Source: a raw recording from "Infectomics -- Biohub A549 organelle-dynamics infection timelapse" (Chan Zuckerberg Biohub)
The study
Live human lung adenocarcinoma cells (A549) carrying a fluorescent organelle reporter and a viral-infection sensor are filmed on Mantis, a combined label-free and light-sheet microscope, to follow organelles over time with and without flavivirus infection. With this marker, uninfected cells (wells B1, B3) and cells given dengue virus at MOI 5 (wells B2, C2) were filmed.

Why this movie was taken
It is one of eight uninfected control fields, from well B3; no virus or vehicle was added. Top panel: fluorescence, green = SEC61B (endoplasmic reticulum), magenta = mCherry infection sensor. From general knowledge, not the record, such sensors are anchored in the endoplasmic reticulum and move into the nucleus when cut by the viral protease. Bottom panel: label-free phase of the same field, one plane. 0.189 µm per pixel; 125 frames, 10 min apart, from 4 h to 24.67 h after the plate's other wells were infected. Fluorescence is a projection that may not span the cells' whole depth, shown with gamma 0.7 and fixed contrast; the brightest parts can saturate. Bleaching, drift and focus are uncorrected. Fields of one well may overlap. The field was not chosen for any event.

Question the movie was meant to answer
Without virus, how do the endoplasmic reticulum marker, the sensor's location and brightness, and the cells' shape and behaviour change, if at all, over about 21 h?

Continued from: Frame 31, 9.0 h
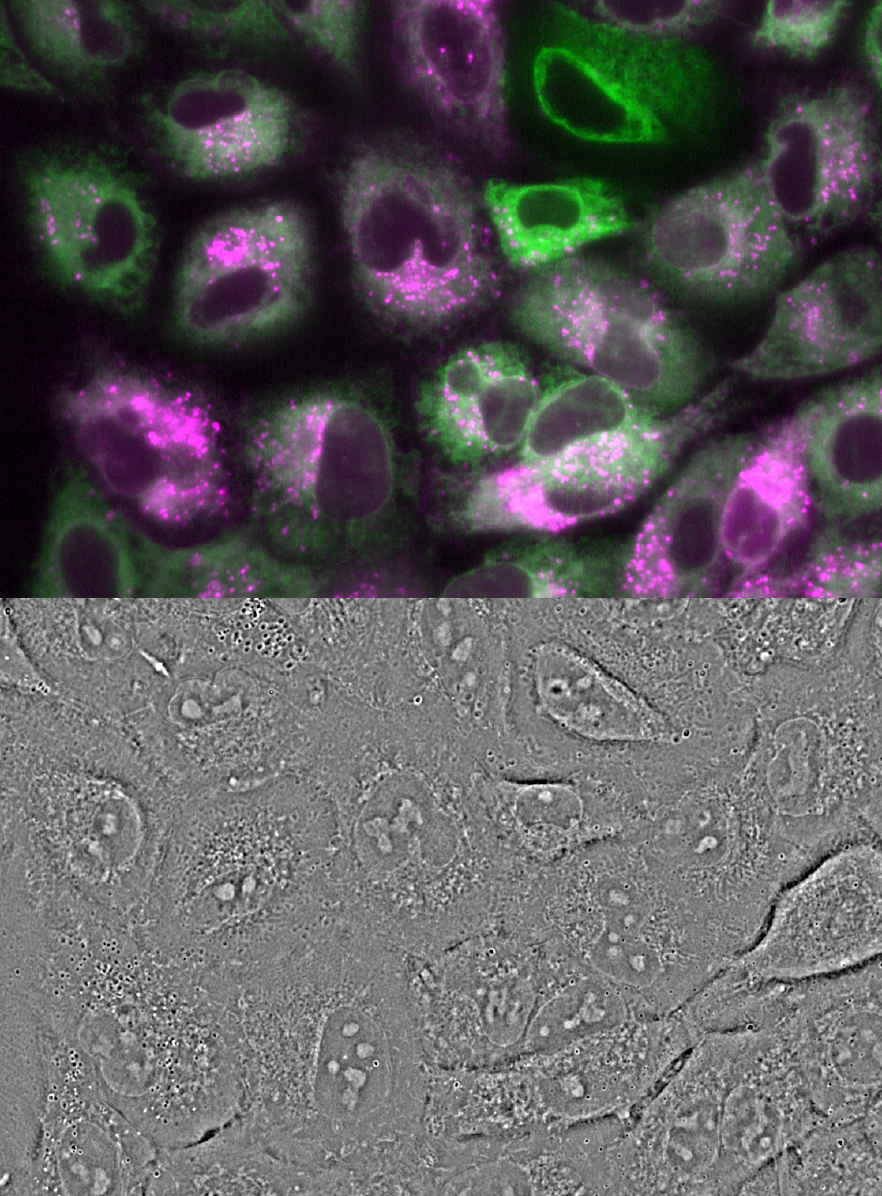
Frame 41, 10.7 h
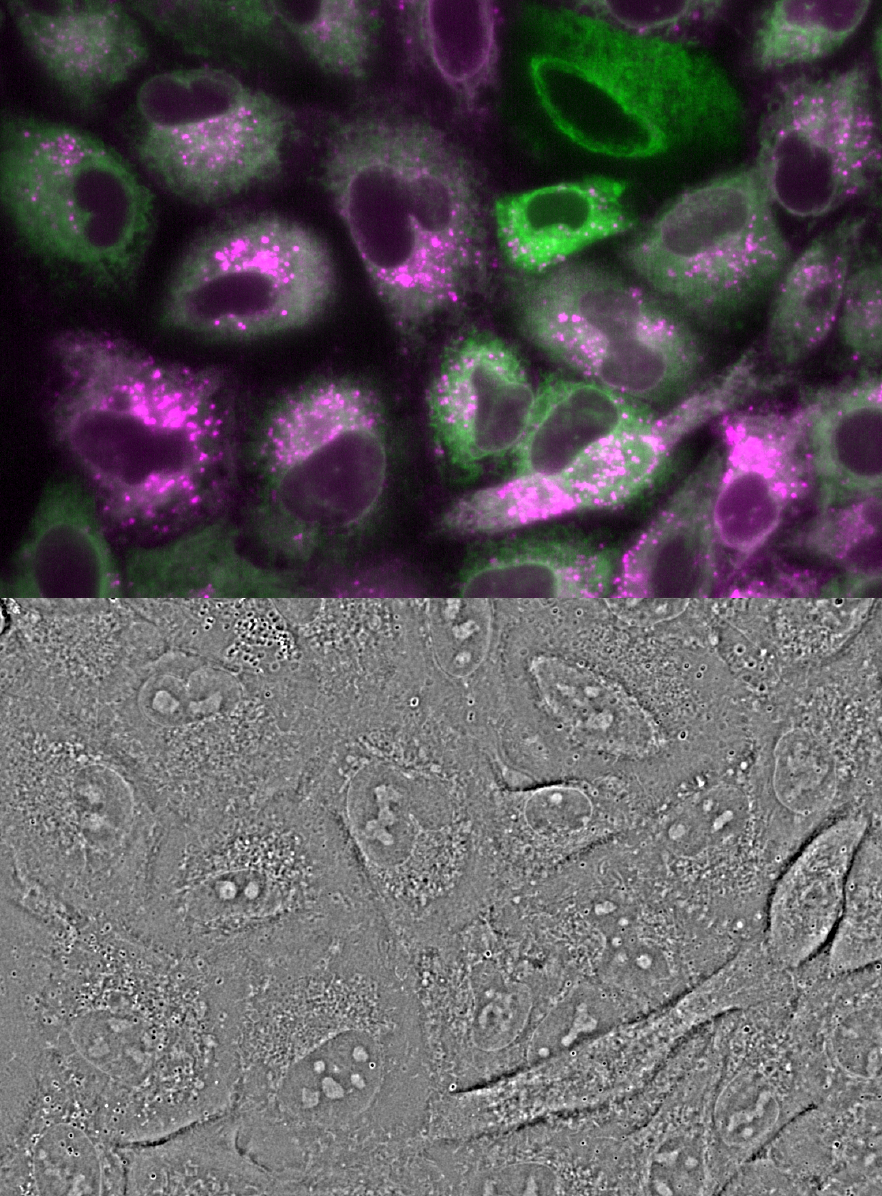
A third uninfected cell divides, the one at the field's edge near the long process of the sensor-rich cell. Already retracting at 9.0 h, it rounds by 9.3 h, splits into two blebbing daughters by 9.5 h and flattens into paired spindle shapes by 10.7 h. Sensor puncta enter both daughters and briefly cluster centrally, then scatter, with no bright nuclear sensor left behind.

In the earlier daughter, the two nuclear profiles fuse into one notched nucleus by 10.7 h, about six hours after division, which now favours lobes of one nucleus over a micronucleus.

The strong SEC61B expresser's nucleus relaxes from a point to a smooth ellipse, so its stretching was reversible. The sensor-rich cell below the first daughters elongates into a spindle, probably polarising, while ER and puncta cover its nucleus; some of that ER may belong to the overlapping daughter.

Two sensor-rich nuclei show a sensor-tinted rim, consistent with uncut sensor in the nuclear envelope.

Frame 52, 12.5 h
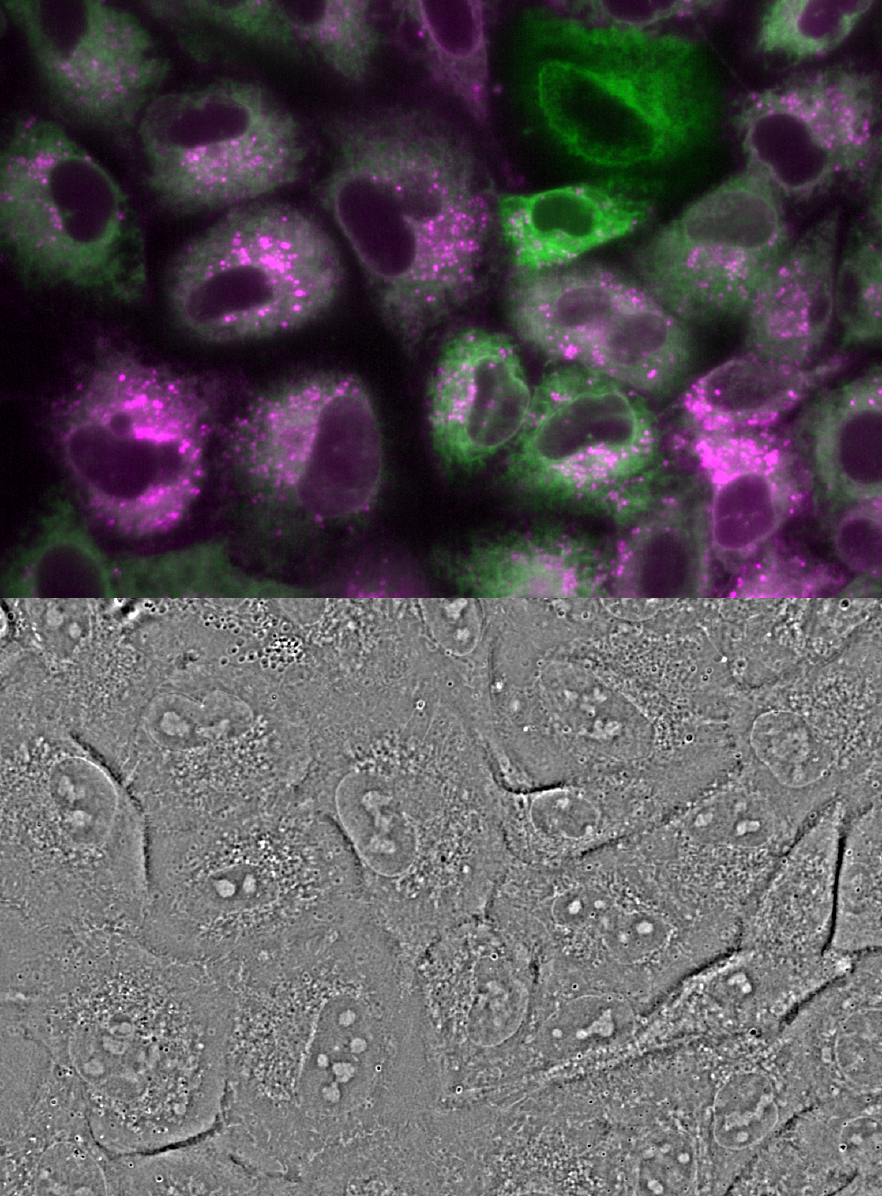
The sensor-rich spindle cell migrates out from over the first daughters, carrying its organelles into its long process. Its dark nucleus appears inside the process by 11.3 h, sensor puncta follow by 11.7 h, and its opposite tail thins and fades by 12.2 h. This fits leading-end advance, nuclear translocation and rear retraction. Its departure uncovers the daughter's own ER and puncta, confirming that the earlier mixed signal was overlap. The dark nucleus in this strong sensor expresser again argues against sensor cleavage.

The other first daughter's nucleus repeatedly shows an internal ER-lined seam, yet phase shows a single oval outline at 12.5 h. The 10.7 h "fusion" is therefore better read as a changing, deep envelope fold, with separate nuclei less likely. The uncovered daughter's nucleus carries a similar line. The adjacent nucleus that pinched at 5.0 h again separates into two rounded lobes, each with a nucleolus, while its cell stays spread, so it is still deforming in interphase.

The strong SEC61B expresser's nuclear rim softens and ER gathers over one side, probably from flattening, though focus may contribute.

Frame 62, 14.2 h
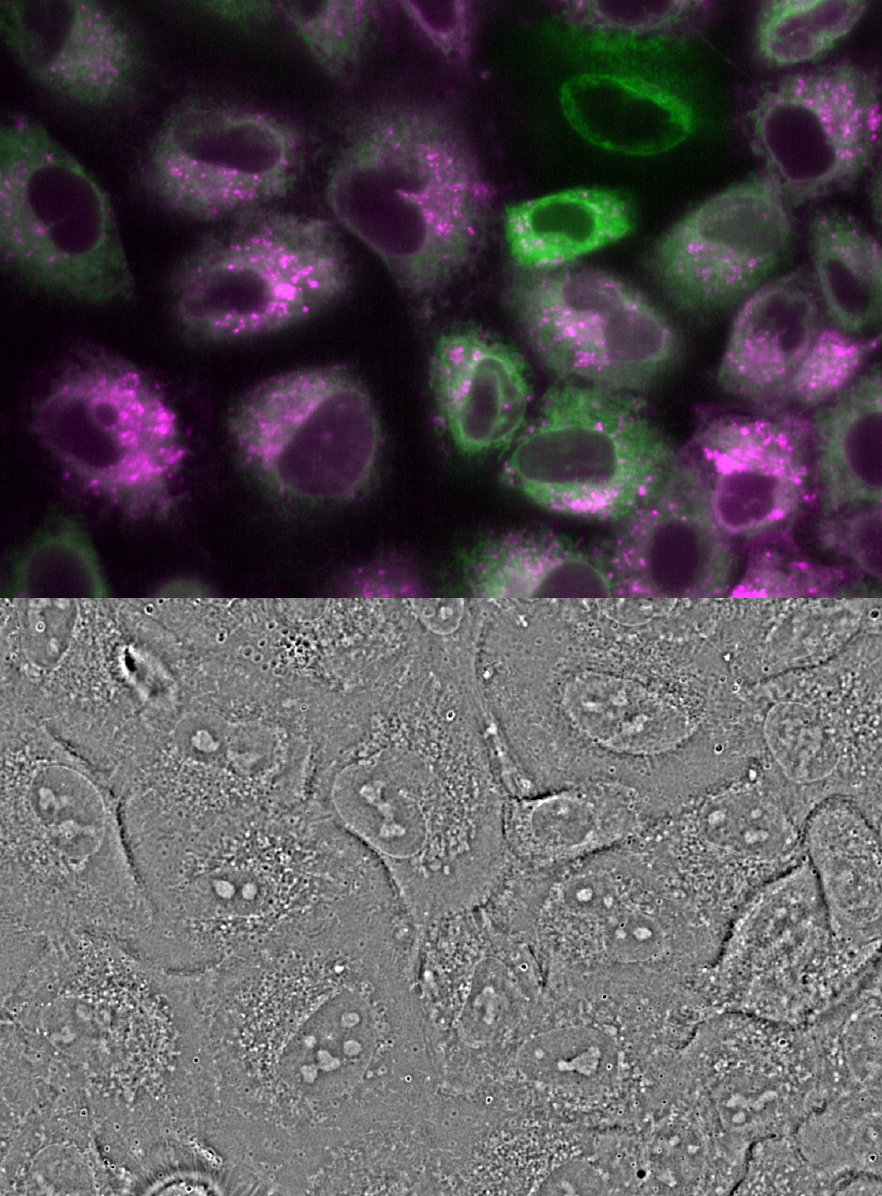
The sensor-rich spindle cell finishes its migration away from the first daughters. Its trailing process shortens from 12.8 h, the cell body compacts by 13.3 h, and by 13.7 h its sensor cluster lies against or over one of the third pair's daughters. Those daughters have broadened from narrow spindles, as cells spreading in G1 would.

The first daughter it uncovered shows an ER-lined seam across its nucleus until about 13.3 h, which fades into a smooth oval by 14.2 h, further evidence that such seams are reversible envelope folds. The adjacent pinched nucleus rejoins into an arch around sensor puncta, again without division.

A SEC61B-positive cell at the field's lower edge pulls in from about 13.7 h and is rounded by 14.2 h with fibres trailing outward, probably entering mitosis; its chromosomes are not visible. The strong expresser loses peripheral ER signal after 13.0 h but keeps its nuclear rim and spread outline, so a focus shift could explain this without ER loss. No new sustained nuclear sensor build-up is evident.

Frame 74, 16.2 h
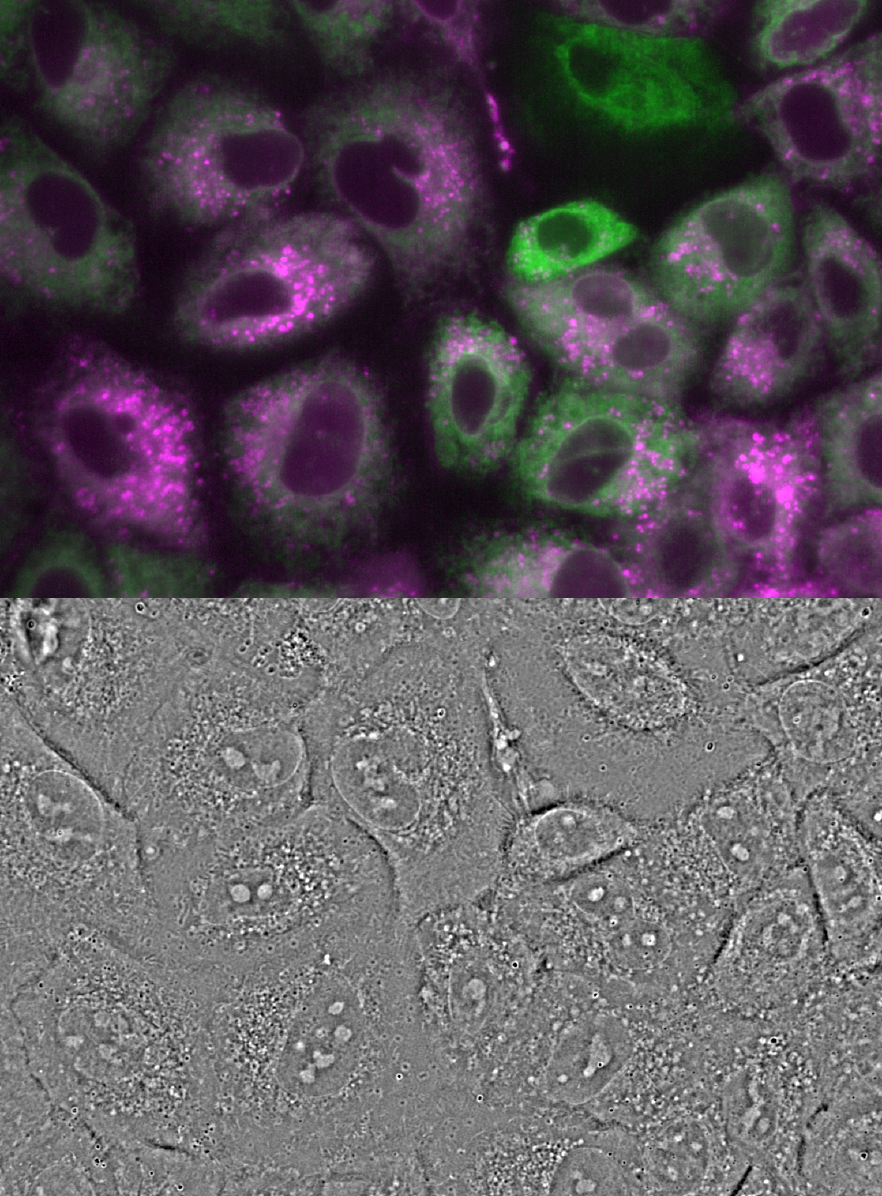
The monolayer stays in interphase, with nuclei deforming and organelles shifting around them. The arched nucleus beside the first daughters narrows to a waist by 14.8 h and resolves into two ovals by 16.2 h, each with a nucleolus and with sensor puncta gathered beside the cleft. The cell never rounds, and this nucleus rejoined after pinching before, so lobes joined by an unseen bridge are likelier than division. In the neighbouring first daughter, the nucleus rotates as puncta move to one flank, and its ER-lined seam returns at 16.2 h, supporting a recurrent envelope fold.

The sensor-rich spindle cell stretches toward the field's edge and probably leaves, uncovering the third pair's daughter without nuclear sensor. In the sensor-rich cell nearby, puncta slide over the nucleus by 15.8 h, which looks like overlap.

SEC61B signal returns over the strong expresser's nucleus, arguing against ER loss. The rounded lower-edge cell is spread again by 14.8 h with no visible split, leaving my suggested mitosis unconfirmed.

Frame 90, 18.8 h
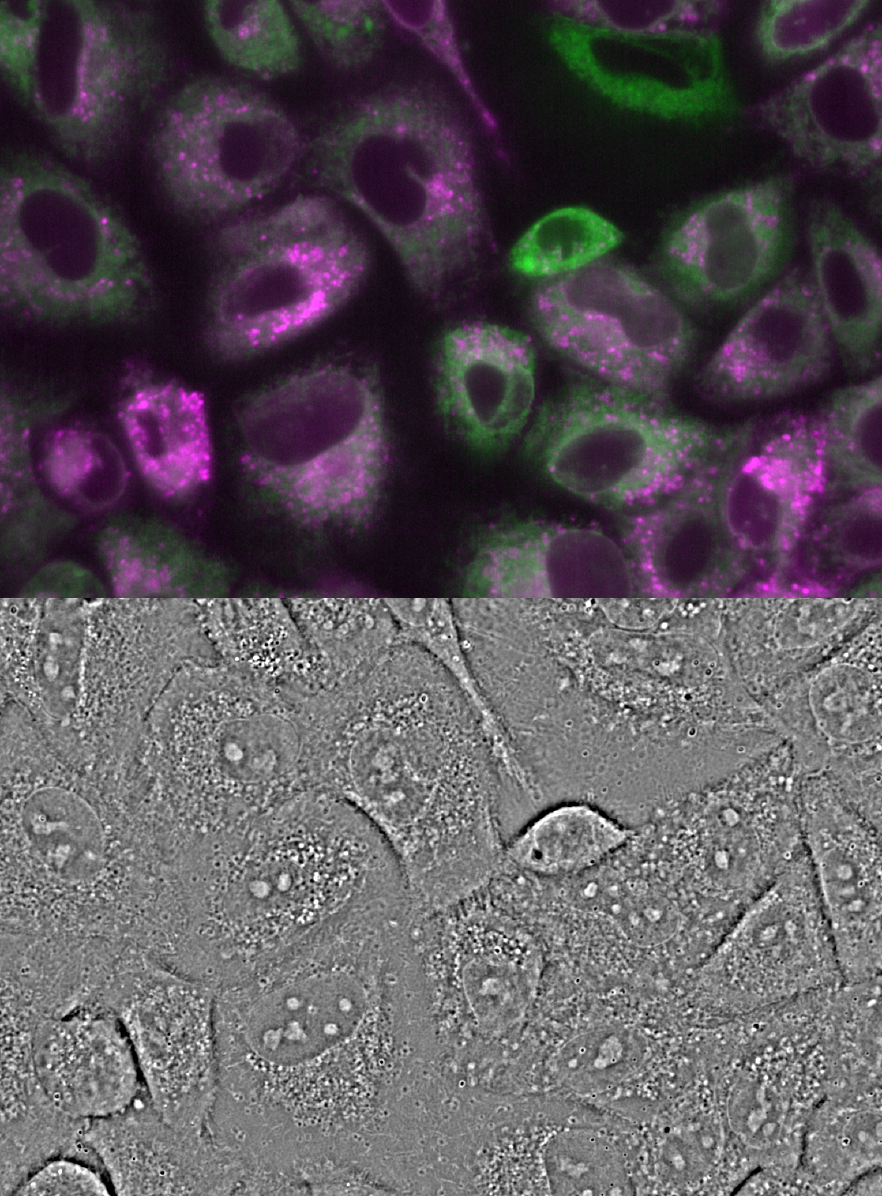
A fourth uninfected cell divides, a sensor-rich cell that stayed in interphase for most of the film. It is still spread at 17.5 h, retracts by 17.7 h, is round by 17.8 h, becomes a two-lobed body with a trailing fibre by 18.0 h and is two separate daughters by 18.2 h. Its sensor puncta lay mostly to one side of the nucleus beforehand, and the daughter on that side keeps roughly three to five times as much sensor signal; probably vesicle position biased the inheritance. In the sister, sensor outlines a round, dark nucleus with a diffuse patch beside it by 18.8 h, consistent with uncut sensor in the re-forming envelope and nearby membrane.

The neighbouring cell's nucleus rotates and shifts to one side while ER and puncta collect opposite, probably through cytoskeletal pulling. The compact SEC61B expresser pulls in to a raised lens shape at the rim of an open gap and does not divide.

The two ovals beside the first daughters rejoin into one notched outline, supporting lobes of one nucleus. The first daughter's seam fades again by 18.0 h. The strong expresser's nucleus re-elongates as overlying ER clears. A cell at the lower edge is rounding; division there is unconfirmed.

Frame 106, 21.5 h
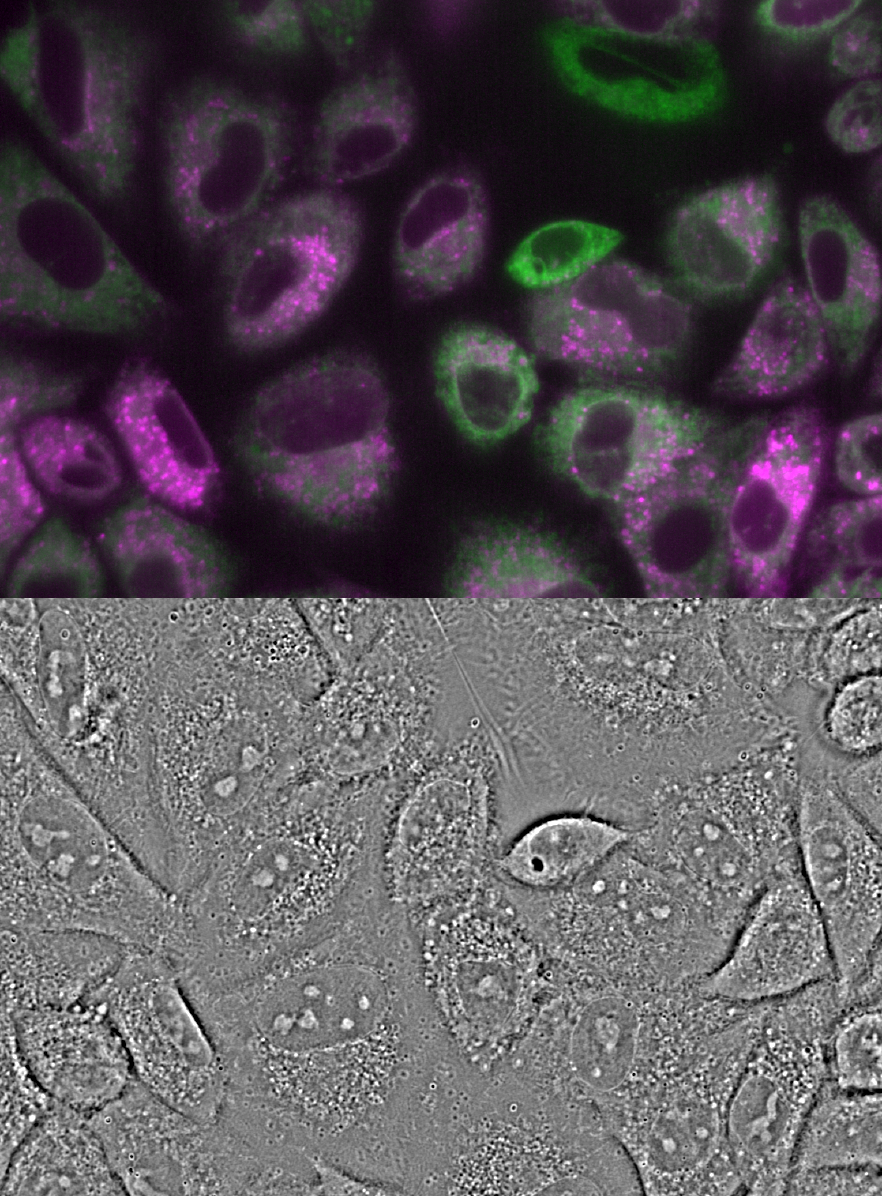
Uninfected cells keep dividing: two more divisions, the fifth and sixth, complete in view, and a seventh is probable. The large cell beside the gap that has opened next to the strong SEC61B expresser has an indented but intact nucleus at 18.8 h. By 19.3 h it is retracting around an irregular dark zone, probably condensed chromosomes. It is furrowed at 19.7 h and two rounded cells at 19.8 h. By 21.5 h both daughters have spread, with sensor puncta beside dark, ER-rimmed nuclei. At the far edge, a cell still attached at 20.7 h is round with a dark central zone by 20.8 h and is a pair by 21.5 h. Farther along that edge another cell rounds by 21.2 h and by 21.5 h has puncta clustered against a dark nucleus, as daughters do, though any sister lies out of view.

The fourth pair continues rebuilding. In the sensor-rich daughter, two dark profiles split by a sensor-bearing band become one elongated nucleus by 20.7 h, again favouring a folded envelope. Its sister's nucleus curves around the sensor patch by 21.5 h and stays dark, so this looks perinuclear.

The first daughter's seam returns, and the strong SEC61B expresser has a bright line across its nucleus, probably an envelope crease. The sensor-rich process bordering the gap withdraws, leaving thin fibres attached to the substrate.

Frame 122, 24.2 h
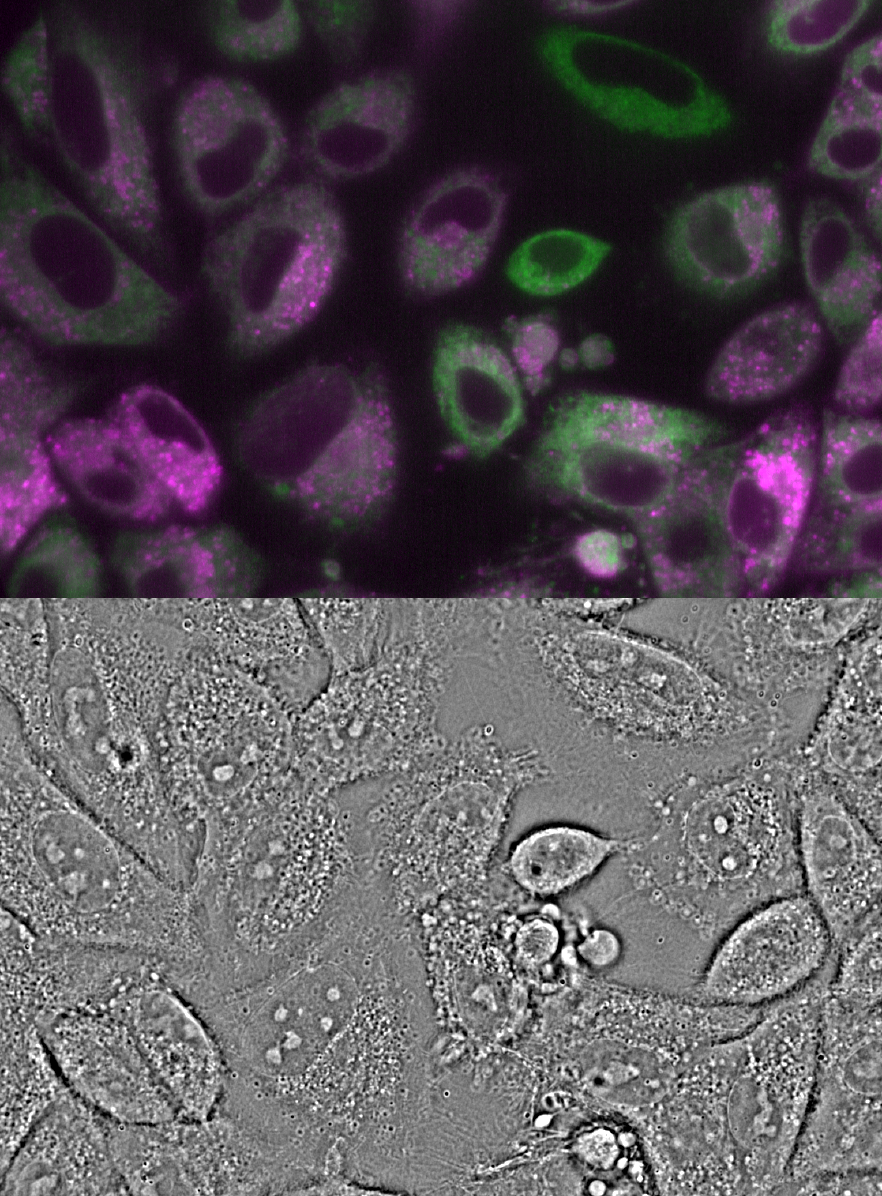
Two uninfected cells die in a way that resembles apoptosis: fast, violent blebbing followed by break-up into rounded bodies. The spread, SEC61B-positive cell at the lower edge is intact at 22.2 h, blebbing all over by 22.3 h and a compact remnant among scattered vesicles by 22.8 h. The cell with the notched, repeatedly pinched nucleus beside the first daughters is still spread at 23.8 h, is a shrunken, blebbing mass at 24.0 h and is fragments by 24.2 h, leaving bare substrate. Each collapse therefore begins within about 10 min. ER marker and sensor are carried into the fragments. Neither cell shows a nuclear sensor build-up beforehand: the first keeps a nucleus dimmer than its cytoplasm, and the second carries a haze shared by both markers, as overlap would give. Death alone thus cannot be read as infection here. Repeated light exposure, reporter stress or nuclear damage could have triggered it.

Neighbours survive. The far-edge pair has flattened around dark, ER-rimmed nuclei, and the fourth pair's rounded daughter has spread against its sister. The first daughter's seam and the strong expresser's crease both fade, supporting reversible envelope folds.

